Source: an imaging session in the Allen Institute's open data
# A drinking neuron drives the spout, while its neighbours develop a burst that earns nothing

A thirsty mouse could bring a water spout to its mouth by activating one neuron in its motor cortex. The neuron chosen for the job turned out to be most active while the mouse drank, when the spout had already arrived. It still delivered 128 rewards in 140 trials, though ever more slowly as the experimenter made its task three and a half times harder.

The most striking change in these 27 minutes happened in other cells. A small group of neighbours began to burst together about one second after the water came. They did so after 15% of the first rewards and 93% of the last, although nothing they did at that moment could move the spout.

## The circuit and the task

The 24 cells lay 150 micrometres deep in primary motor cortex, in upper layer 2/3, of a three-month-old male mouse. They are neighbours in the sense of sharing a field about a millimetre wide. In general, neurons in this layer combine sensory, thalamic and local input and pass the result to the deeper neurons that command movement. The type of these particular cells is not recorded. The mouse carried the gene-editing enzyme Cas9, but no edit is documented, and neither is the amount of earlier training.

The cells were imaged 58 times a second, first for about 100 seconds without a task. Their fluorescence is an indirect measure of firing. Activity is given here as a percentage above each cell's slowly varying baseline, unless raw brightness is named.

Each trial began with a sound and with the spout 7 millimetres from its drinking position. The brighter the chosen cell, called the conditioned cell, the faster the spout advanced. If it arrived within 10 seconds, a lick released water. After a reward, the next trial waited until the cell had quieted. The signal needed to complete the trip was raised to 1.5, 2.1 and 3.5 times its starting value at about trials 21, 71 and 103.

In published work on this kind of task, mice raise the conditioned cell's activity within tens of trials, mostly in the last second before reward, while most neighbours change little (Daie and colleagues, bioRxiv, 2026). The measurements below all come from one session in one mouse.

## 1. The conditioned cell is most active after its job is done

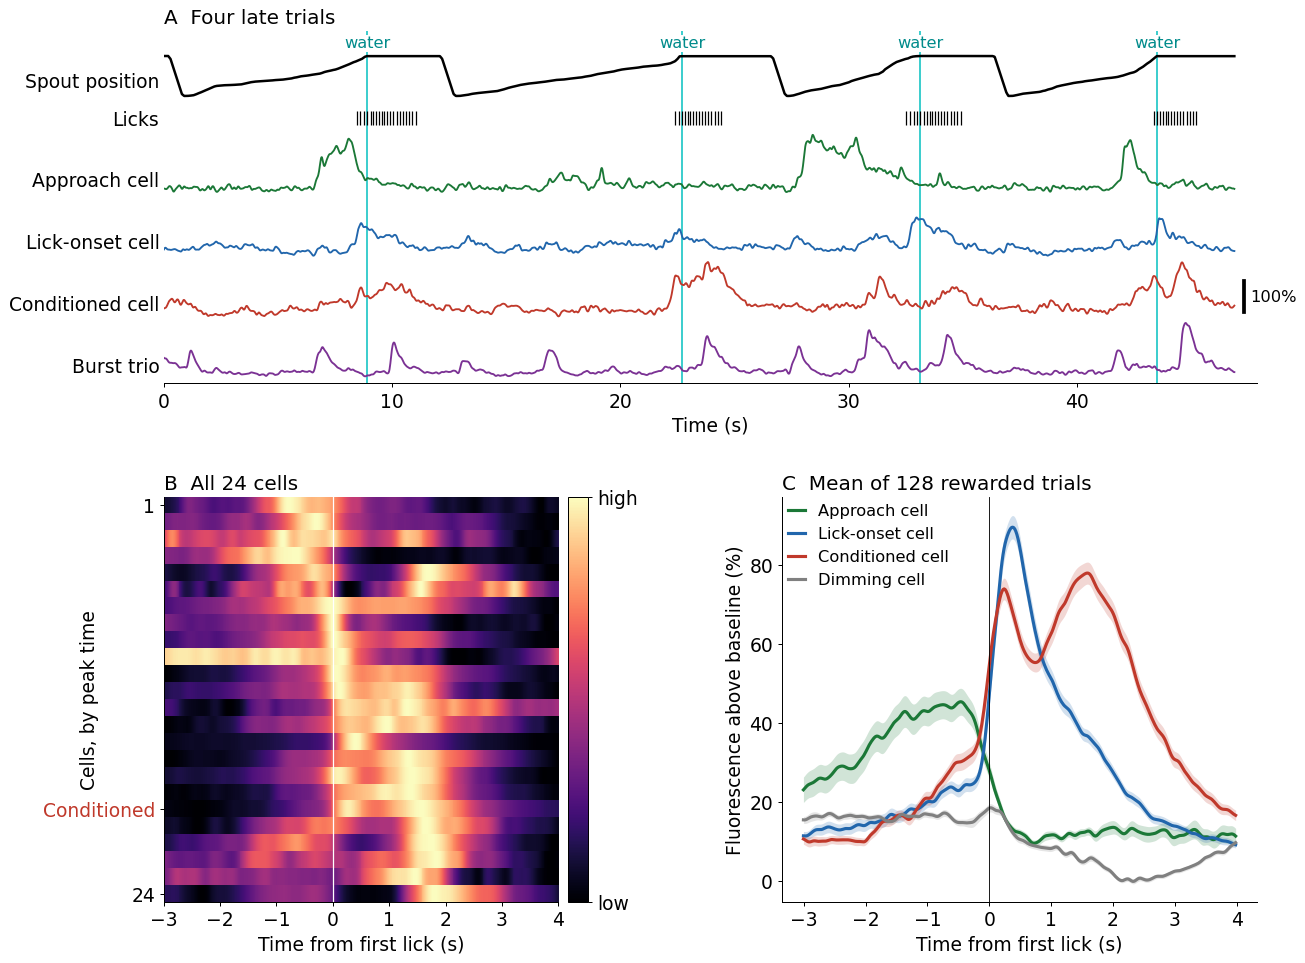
*Activity around drinking. In B, each cell is scaled to its own range; half of the trials set the order and the other half are shown.*

The conditioned cell averaged 18% above baseline while the spout travelled and 68% in the two seconds after water. It was more active after the reward than before it on 126 of 128 rewarded trials. Its response had two humps, one about 0.2 seconds after the first lick and another at 1.6 seconds. It ignored the start of the trial, which drew a small response from 17 of the other 23 cells. That may reflect how it was chosen, since the published task picks cells that respond weakly at trial start.

The cell followed drinking more closely than the spout's arrival. On two late trials the mouse let the spout stand for 0.6 and 1.0 seconds before licking. The cell stayed low as the spout arrived and rose with the drinking. It also rose, from 19% to 31%, at the start of 36 licking bouts that brought no water, although its typical neighbour rose as much. Sustained dry licking drove it less than drinking did (43% against 61%), but dry licking was also slower, so this does not establish a signal for water itself.

The likeliest source is input related to mouth movements or the sensations they cause. The cell also brightened during bursts of its neighbours when the tongue was not touching the spout, and this helped to move the spout during trials. Most other cells brightened more at those moments, so some of that signal may be light from surrounding tissue and not the cell's own firing.

## 2. Activity passes between cells around the first lick

All 24 cells varied around the first lick more than they did around randomly shifted times, though the weakest changes could be background light. Five peaked 0.4 to 0.9 seconds before it, nine within 0.4 seconds of it, and ten 1.0 to 1.8 seconds after it. Many had two peaks, and the balance between them shifted. The order held between alternate trials (rank correlation 0.77) but not between the first and second halves of the session (0.24). The number of cells peaking late grew from 5 to 15, largely because of the burst described in the next section.

Two cells show the handover clearly. An approach cell was strongly active 24% of the time shortly before the first lick, and less than 2% of the time during drinking. As it shut off, a lick-onset cell rose to about 90% above baseline, peaking 0.4 seconds after the tongue touched. Such opposite responses cannot come from a single background glow shared by all the cells. They suggest separate inputs for waiting and for licking, perhaps with local inhibition silencing the first when the second begins.

The cells also had much in common. One shared fluctuation, which probably includes background fluorescence, accounted for 42% of their variance during the task and 52% before it. Pairs that were active together before the task were largely the same pairs during it (correlation 0.88 across pairs, or 0.50 with the shared fluctuation removed). The task seems to have recruited existing partnerships.

One cell dimmed during drinking, from 16% above baseline to zero. It may not have been inhibited at all. It dimmed about 1.4 seconds after any surge in its neighbours, both before and during the task (correlation about −0.5 in each). That delay would suit a dilating blood vessel shading the cell. Such shadows can be as large as real activity signals (Yogesh and colleagues, eLife, 2025).

## 3. A burst one second after water goes from rare to routine

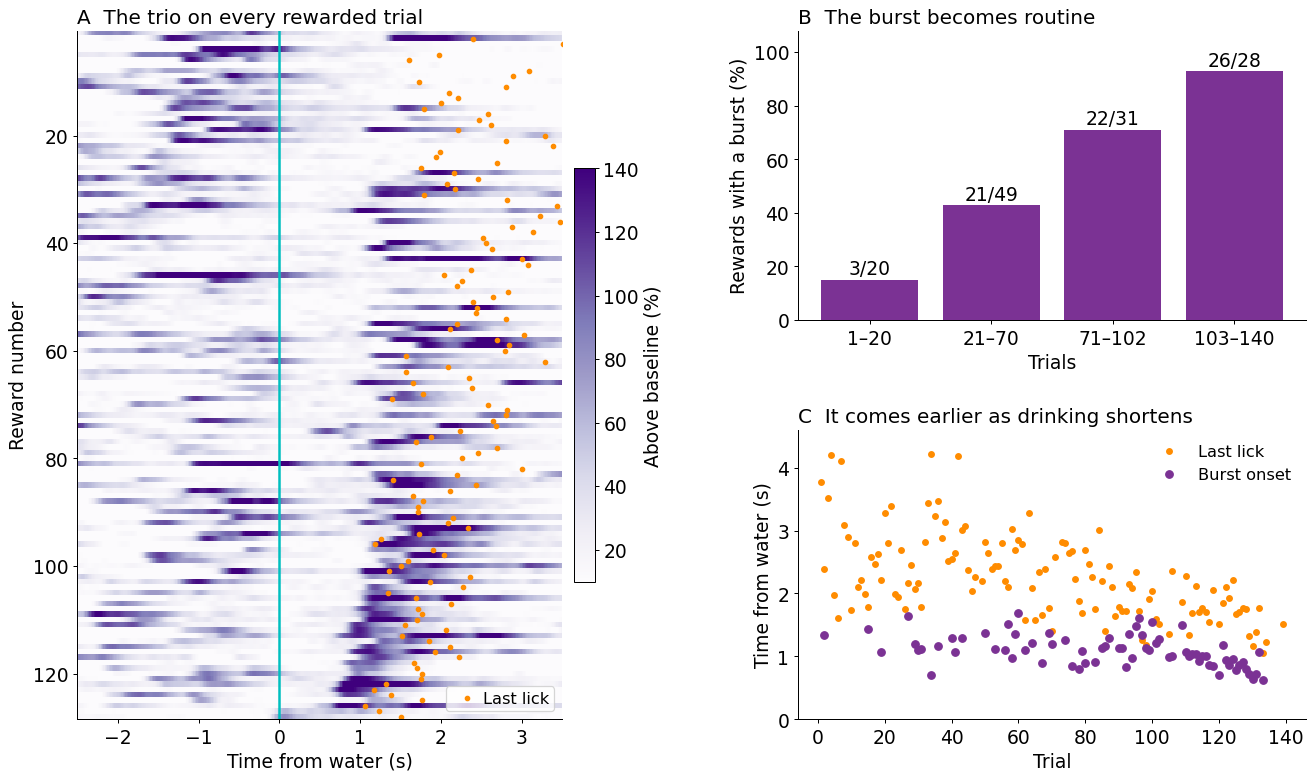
*The mean activity of three cells that burst together. A burst is a rise of at least 50 percentage points between 0.6 and 2.2 seconds after water.*

Three cells, the trio, fell quiet as drinking began. About a second later they either burst or stayed quiet. Across the four difficulty levels they burst after 3 of 20, 21 of 49, 22 of 31 and 26 of 28 rewards.

The event was close to all-or-none. The median rise was 117 percentage points on burst trials and 8 on the rest, with few trials in between. Its size hardly changed over the session. What changed was how often it came, and when: its onset moved from about 1.2 seconds after water in trials 21–70 to 0.9 seconds in the final block. Two more cells clearly joined it, rising by an extra 32 and 24 points on burst trials.

The trio had not simply become more excitable. Away from the reward it burst about six times a minute in each of the last three blocks, and twice as often in the first. It also burst before the task began, about eight times a minute. In the first block its usual moment was the two seconds before water, when it burst on 16 of 20 trials, against about half of later ones. An existing pattern had become attached to a new moment in the trial.

Movement of the image is an unlikely cause. The trend remained on trials when the image had barely shifted, and the approach and lick-onset cells differed by no more than 3 points between burst and non-burst trials. Longer trials did not explain the burst once time in the session was taken into account.

Nor did the burst simply mark the end of drinking. It began while the mouse was still licking on 71 of 72 occasions, a median of 0.85 seconds before the last lick. Drinking did shorten over the session, from 2.5 to 1.7 seconds. But among trials at the same stage, an early burst did not predict an early stop (correlation 0.03).

My guess is that the trio accompanies a body movement, such as a shift of the forelimbs, which the mouse holds back while it takes the water. As thirst fades, that movement would break through sooner and more often. Movements that a task does not ask for are known to shape activity widely in the mouse brain (Wang and colleagues, Nature Neuroscience, 2025).

A second possibility is a habit spilling over from the task. When the trio burst in mid-trial, the whole group brightened, and the conditioned cell rose from 10% to 29% and so sped the spout. The pattern was therefore useful at other moments and could have been reinforced. Thirst, practice and difficulty all changed together, so this session cannot choose between them.

## 4. Rising demand was met by longer trials and a slightly brighter cell

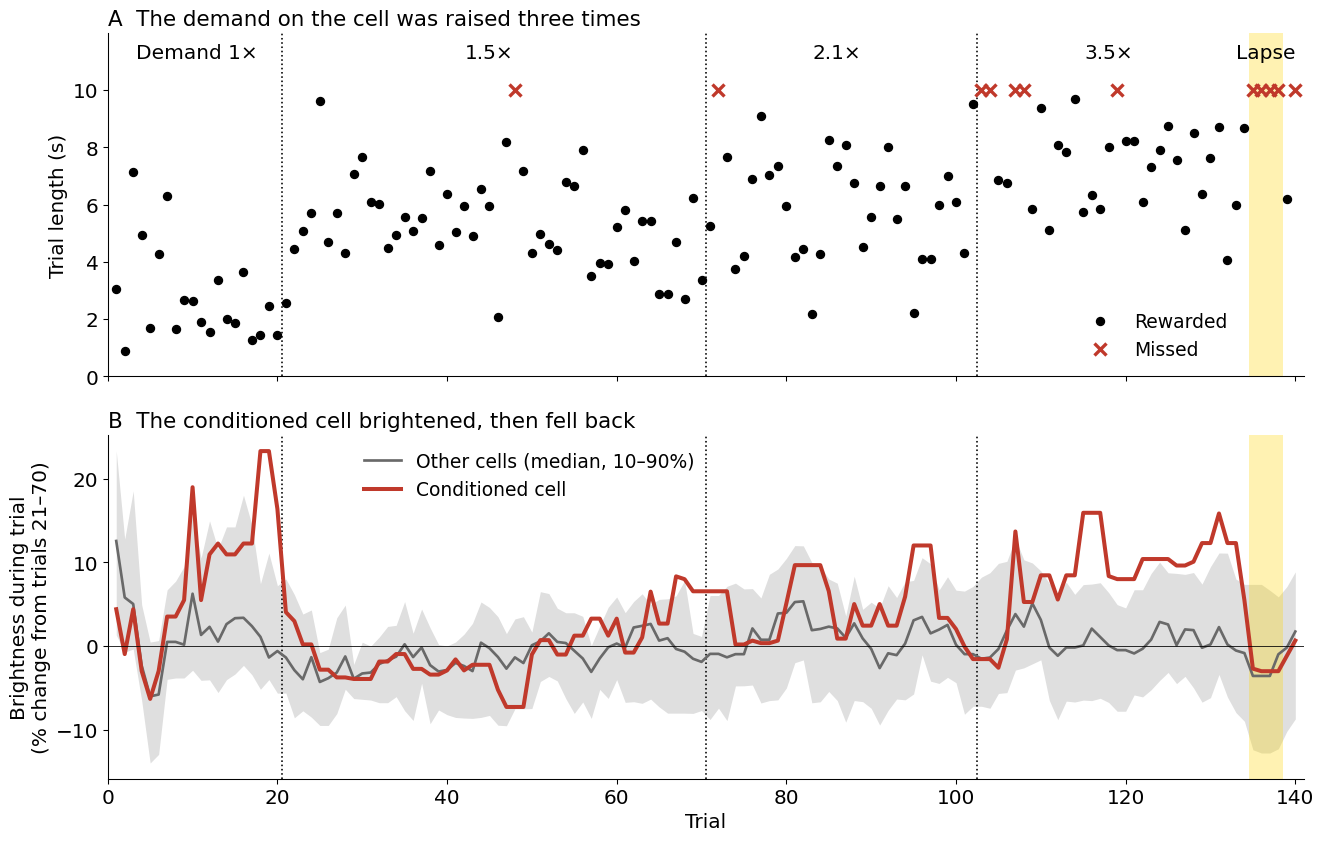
*Trial length and raw brightness across the session. Lines in B are running medians over five trials.*

Early success required no learning. The starting threshold sat close to the cell's resting brightness, so even small fluctuations nudged the spout forward. Its activity before the task would have completed the trip in every 10-second stretch at the first difficulty, and in 93% at the second. At the hardest setting it would have done so in only 35%.

Over the whole session, the extra demand was paid mainly in time. Median trial length, counting misses as 10 seconds, grew from 2.2 seconds to 5.2, 6.0 and 8.1. The conditioned cell was no brighter during late trials than during the first 20 short ones.

From the second block onward, however, it did brighten. After the last step the mouse missed four of six trials, then succeeded on 24 of the next 25. During that run the cell's raw brightness within trials was 13% higher than in trials 21–70. This was the largest increase among the 24 cells; the median neighbour gained 3%. Because only brightness above threshold counts, this small change made the spout's driving signal about 70% stronger. Only 16 of those 50 earlier trials had enough average drive to meet the final demand. The climb was gradual, and half of it was already in place in trials 71–102, before the last step.

About three quarters of the increase lay in the cell's floor, the level it held between transients. This was not just the tail of the previous drink, because it remained when trials were compared at the same delay after reward. The cell also gained in the last second before arrival, from 30% to 43% above baseline, as the published work would predict.

The case for learning is incomplete. The floor fell from 11% to 1% above its earlier level when the mouse lapsed near the end, which steady optical drift would not do. But it was about as low on the five earlier misses of that block, so the gain came and went. The successful run was singled out after the fact, and over the whole final block the gain was 9%. Other cells changed as much, apparently through drift: the dimming cell brightened by 12% and the lick-onset cell faded by 13%. Measured against its own moving baseline, the conditioned cell's rise across whole trials was small and uncertain, from 15% to 19%.

A fluctuating increase in excitatory input, tied to effort or posture and added to some drift, would produce this pattern. The data do not require any change in the cell's synapses.

## 5. The whole group builds up as the spout nears

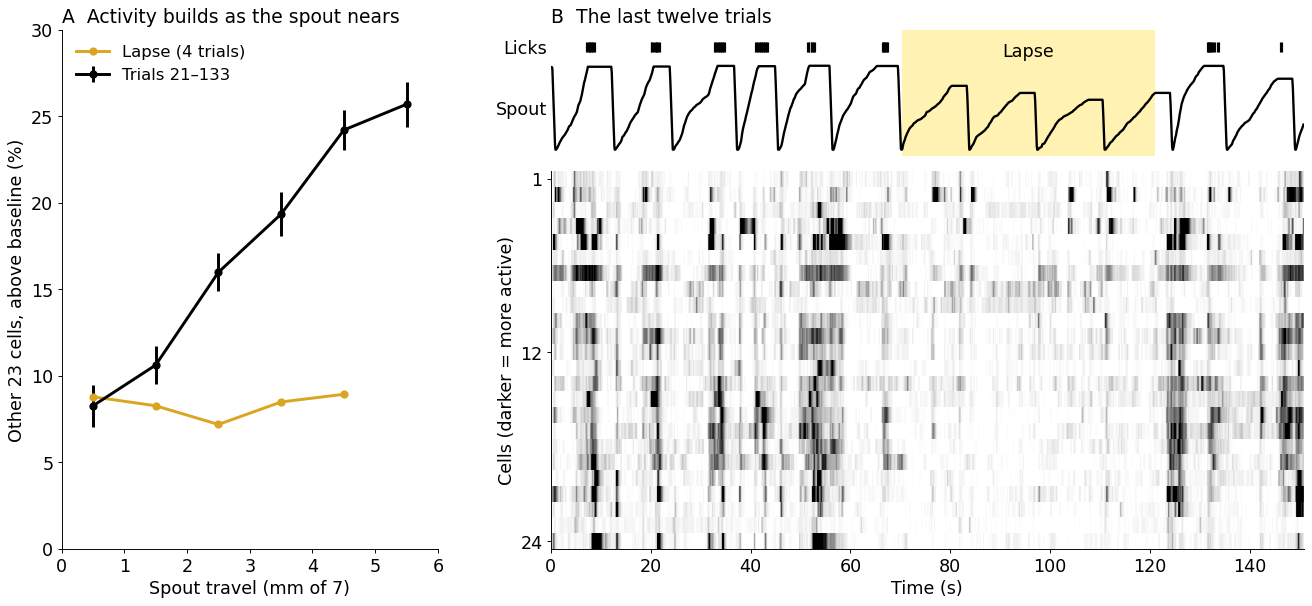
*Left: activity during the approach, leaving out the first second of each trial and everything from 0.4 seconds before the first lick. Right: the end of the session.*

The other 23 cells averaged 10% above baseline when the spout had travelled 1 to 2 millimetres, and 24% when it had travelled 4 to 5. The rise appeared on 86 of 101 trials, and 23 of the 24 cells showed it individually, including the conditioned cell.

Some such relation is built into the task, since activity moves the spout. But when stretches of activity recorded away from licking were made to drive a simulated spout, they gave a rise of about 2 points, against the 14 observed. Spout position predicted the group's activity on held-out trials somewhat better than elapsed time did, explaining 12% of the variance against 7%. That advantage was modest, and most of it went once the conditioned cell's own activity was allowed for.

The mouse was ready as the spout came within reach. At every difficulty, its first lick came about 0.2 seconds after the spout passed 6 millimetres. Its tongue touched before the trip was complete on 40% of rewarded trials in the first block and 93% in the last, a change explained by the slower spout and not by better anticipation.

The build-up probably reflects preparation to lick, or reaching movements of the tongue that fall short of the sensor. It could also close a helpful loop: a nearer spout excites the circuit, the conditioned cell is carried along, and the spout comes faster. That loop is an inference, because the spout was never advanced independently of the cell.

## 6. For a minute, the approaching spout drew no build-up

After trial 134 the mouse missed four trials in a row. The conditioned cell's resting signal still carried the spout 4.1 to 5.3 millimetres each time. No lick was recorded for 64 seconds, but that says little, because the tongue never reached the approaching spout before 5.7 millimetres. The episode gave an accidental test of whether the spout's approach is enough to excite the circuit.

Apparently it was not. With the spout at 4 to 5 millimetres, the other cells stayed at 9% above baseline, against the usual 24%. On the seven earlier misses they had averaged 25% at that distance, although three of those were nearly as flat. Twenty-one of the 24 cells were less active than during the approaches of the preceding trials. The cells were still healthy and in view. The lapse ended with a broad surge, with the spout out of reach, that took the conditioned cell to about 58% and its neighbours to 48%. The mouse won the next trial.

The build-up therefore seems to depend on the animal's state. Mice are known to slip into disengaged periods that track pupil size and movement (Hulsey and colleagues, Cell Reports, 2024). Satiety or a drop in arousal is plausible after so many rewards, and the two rewards that the mouse was slowest to collect came just before and just after the lapse. But this was one episode of four trials, with no pupil measurement.

## 7. One trial affects the next mainly through its timing

The conditioned cell's lingering activity carried a cost. The more active it remained about three seconds after the spout arrived, the longer the next trial was delayed (rank correlation 0.54). This follows from the rule that the cell must first quiet down. Waits from water to the next trial ranged from 4 to 17.5 seconds. The rule loosened each time the demand rose, and in the final block three quarters of the waits were at the minimum.

At a given stage of the session, longer waits were followed by somewhat faster trials (correlation −0.30 between wait and trial length), in which the cell's floor tended to be higher. One reading is a state of raised activity lasting several seconds, which first holds up the trial and then speeds the spout. This remains a guess, because the lingering activity did not itself predict the next trial's length (correlation −0.05).

Little else carried over. The next trial's length was not predicted by the previous trial's length, by the size of the drinking response or by the trio's burst. The conditioned cell also responded no more to water after a slow trial than after a fast one (correlation −0.04), so it gave no sign of tracking how hard a reward had been to earn.

## What this session suggests

These cells behaved like a circuit organised around getting ready to drink and then drinking. The interface tapped one member and converted its modest activity before the lick into spout movement. When more was demanded, trials took longer and that cell gradually ran a little brighter, though whether through learning is unclear.

The trio shows that a large and well-timed change can develop within half an hour at a moment when activity earns nothing. Such a change could easily be taken for learning of the task. Here it may just as well reflect a mouse that was becoming less thirsty. The cells were few and hand-picked, and their signals include light from surrounding tissue, so the proportions describe this group and not motor cortex as a whole.

